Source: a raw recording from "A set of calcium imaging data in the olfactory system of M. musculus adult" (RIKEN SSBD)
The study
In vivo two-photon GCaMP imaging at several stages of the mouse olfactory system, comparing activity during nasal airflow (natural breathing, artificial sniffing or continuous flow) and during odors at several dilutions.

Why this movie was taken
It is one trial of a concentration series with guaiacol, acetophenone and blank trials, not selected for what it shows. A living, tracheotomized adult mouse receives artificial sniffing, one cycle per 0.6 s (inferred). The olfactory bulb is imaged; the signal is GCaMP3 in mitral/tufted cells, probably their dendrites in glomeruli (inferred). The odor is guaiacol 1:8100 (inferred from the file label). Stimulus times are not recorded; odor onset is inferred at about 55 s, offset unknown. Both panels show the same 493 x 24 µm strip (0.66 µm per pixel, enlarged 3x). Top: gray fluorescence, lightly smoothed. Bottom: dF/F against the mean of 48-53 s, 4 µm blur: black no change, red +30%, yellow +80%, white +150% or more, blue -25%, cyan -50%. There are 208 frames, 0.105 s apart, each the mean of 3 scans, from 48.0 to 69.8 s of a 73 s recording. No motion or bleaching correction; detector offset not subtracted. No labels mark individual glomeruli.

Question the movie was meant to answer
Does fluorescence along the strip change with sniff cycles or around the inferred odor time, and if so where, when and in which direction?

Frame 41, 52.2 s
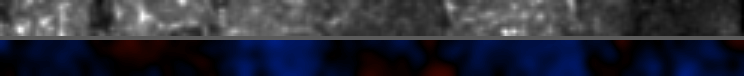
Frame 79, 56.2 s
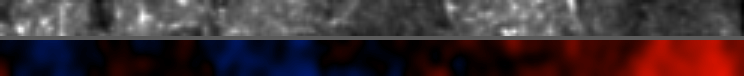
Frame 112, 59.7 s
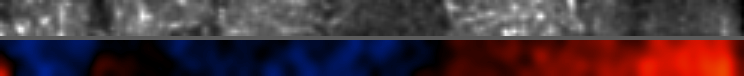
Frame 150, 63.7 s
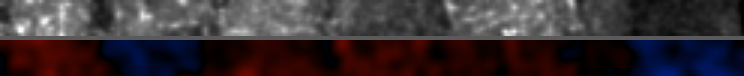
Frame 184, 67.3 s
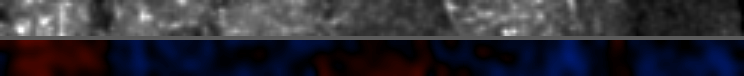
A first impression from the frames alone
A second guaiacol-activated structure may sit at the outer edge of the suppressed first domain and fade before the far domain does. Seen: a patch only a few micrometres wide at the strip's very edge is strongly positive at 56.0, 56.6, 57.3, 57.9 and 58.5 s. It is still raised but smaller at 59.2-59.8 s and is gone or nearly gone by 60.4-61.1 s. Over the same period the rest of the first domain falls below its mean, so the signs are opposite within about 10-20 µm. The notes do not mention this patch. Inference: it may be the edge of another guaiacol-responsive glomerulus, or a juxtaglomerular process, lying mostly outside the strip. Its earlier fading suggests faster adaptation than in the far domain. If a strongly driven glomerulus adjoins the first domain, it would be a nearer candidate source of lateral inhibition than the far domain, some 400 µm away. Edge effects are the main alternative, because the border pixels are dim. Wrapping of the blur from the far end is unlikely, since the extreme far edge is itself dimmer than this patch and the patch occupies only the lower part.

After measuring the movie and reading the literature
An odor-excited neighbor beside a suppressed brain patch
At the very edge of a mouse olfactory bulb recording, a corner about 6-10 micrometres wide brightened in 4 of 4 odor trials while the tissue beside it ended up dimmer, and in 5 of 5 trials it already peaked slightly earlier in each sniff before odor, so it is probably the rim of a separate neighboring unit; its apparent early fading with guaiacol came mostly from which still frames were picked.

Two limits come first: with no full field and no manipulation, neither the identity of this patch nor any inhibition by it can be tested here.

In the bulb, each glomerulus gathers input from one receptor type, so neighbors can answer one odor with opposite signs (established knowledge). Is the bright corner beside the suppressed first domain a separate odor-driven structure, and does it fade early?

The patch is real. In guaiacol 1:8100 the gray panel rises by 63% at the corner pixel and by about zero five pixels (10 um) inward. The 3x3 corner gains 38%; all 28 same-sized blocks in the first domain fall by 8-16%. The pixels are well lit, unsaturated and steady.

It repeats in 4 of 4 odor trials, two odors at two doses, so it is not guaiacol-specific. In the one blank the ranking reverses: the corner gains 12% and the first domain 26-51%. Blur, motion or an edge artefact would not do this.

The best evidence needs no odor. Before stimulation the corner leads the first domain in 54 of 55 sniffs across 5 of 5 trials, by 20-52 ms in odor trials and 127 ms in the blank; 30 null blocks stay within -14 to +8 ms. The lag steps to near zero 10-12 um inward, matching the response border. Two functional compartments are thus seen. That the outer one is a glomerulus is inferred; a single cell or process remains possible, and the large blank lead is unexplained.

The reported fading is mostly a sampling effect in guaiacol. Stills about 0.63 s apart met a 0.60 s sniff, sliding from peak to trough. Using every frame, the corner keeps 86% of its early response and the far domain 85%. Against a full dismissal: the corner sags slightly near the end and stops about one sniff before the far domain, and at the higher guaiacol dose the ratios are 0.86 and 0.97. In acetophenone the corner declines to 0.43-0.55 while the far domain holds at 0.87-1.00; adaptation and bleed from the collapsing first domain cannot be separated.

The idea that the corner inhibits the first domain is untested and not favored. The higher guaiacol dose raises the corner from 38 to 62% with similar suppression, and acetophenone suppresses far more for similar corner activity. Published mapping finds strong lateral inhibition sparse and not organized by nearness, though subthreshold inhibition falls with distance.

Excited and suppressed M/T glomeruli are already described together. This adds one border in one mouse, so interest is low. The source paper could not be read.

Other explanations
1. One juxtaglomerular cell or process: about 15%. For: tiny area, bright structured pixels. Against, weakly: patch widens to the border, uniform lag over columns 0-4. Needs a full field. 2. Border, scan or averaging artefact: about 2%. Against: only the lower part; in acetophenone the top edge follows the first domain's suppression; reversed rank in the blank; present in the gray panel. Row-scan delay does not explain the lead (same-row comparison). 3. Blur wrap-around: under 1%; in acetophenone 1:8100 the far domain stays above baseline after odor while the corner falls to about -50%. 4. Motion: about 1%; largest shift 0.12 pixel in the five trials, worth about 3% at most, against rises of 38-64%. 5. Out-of-focus light or neuropil from another active region: may contribute (about 15%), can coexist; the lag step argues against it as sole cause.

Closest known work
Nearest: PMC11908152 (passages opened): two-photon imaging of M/T glomeruli in awake mice, acetophenone included; excited and suppressed glomeruli in the same preparations, stronger excitation accompanying stronger suppression, no evident clustering of response types. Same: mixed signs among M/T glomeruli. Differs: awake, whole fields; the passages read show no sniff-phase step across one border. What is left as new is only this one border, with a phase step before odor matching a sign change during odor. PMC6367436 (passages opened): strong lateral inhibition is scarce, from unorganized glomeruli, rate roughly constant to 1 mm; nearness alone does not favor the corner. PMC4801895 (passages opened): subthreshold inhibition distance-dependent, within about 500 um, under 50 ms; allows either source. PMC3610170 (passages opened): M/T glomerular imaging and sniffing; no matching case in those passages. PMC3578271 (abstract opening only): most responding juxtaglomerular cells lie within 20 um of a glomerulus of the same specificity; relevant to rival 1.

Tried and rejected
Early fading in guaiacol: rejected as a difference in decline during odor; a one-sniff earlier end remains. Guaiacol specificity: rejected, acetophenone excites the corner in 2 of 2 trials. Motion, duplicate frames, saturation: checked in all five trials; 0.5% of corner pixel values saturate in Gua2700 only, which can only understate that rise. Row-scan delay as the cause of the phase lead: rejected. Removing an assumed 30% or 60% first-domain share leaves guaiacol responses with no clear fade (59, 63, 56; 107, 122, 111%), but the fractions are arbitrary and the 30% case in the blank gives -1, 10, 5%. Processing limits: each frame averages 3 scans, contrast is fixed with unknown offset, and smoothing is light, so percentages differ from the color panel and mixing across the border is likely; these could alter amplitudes and slopes, but would not create opposite signs or a phase step. The excerpt ends at 69.8 s.

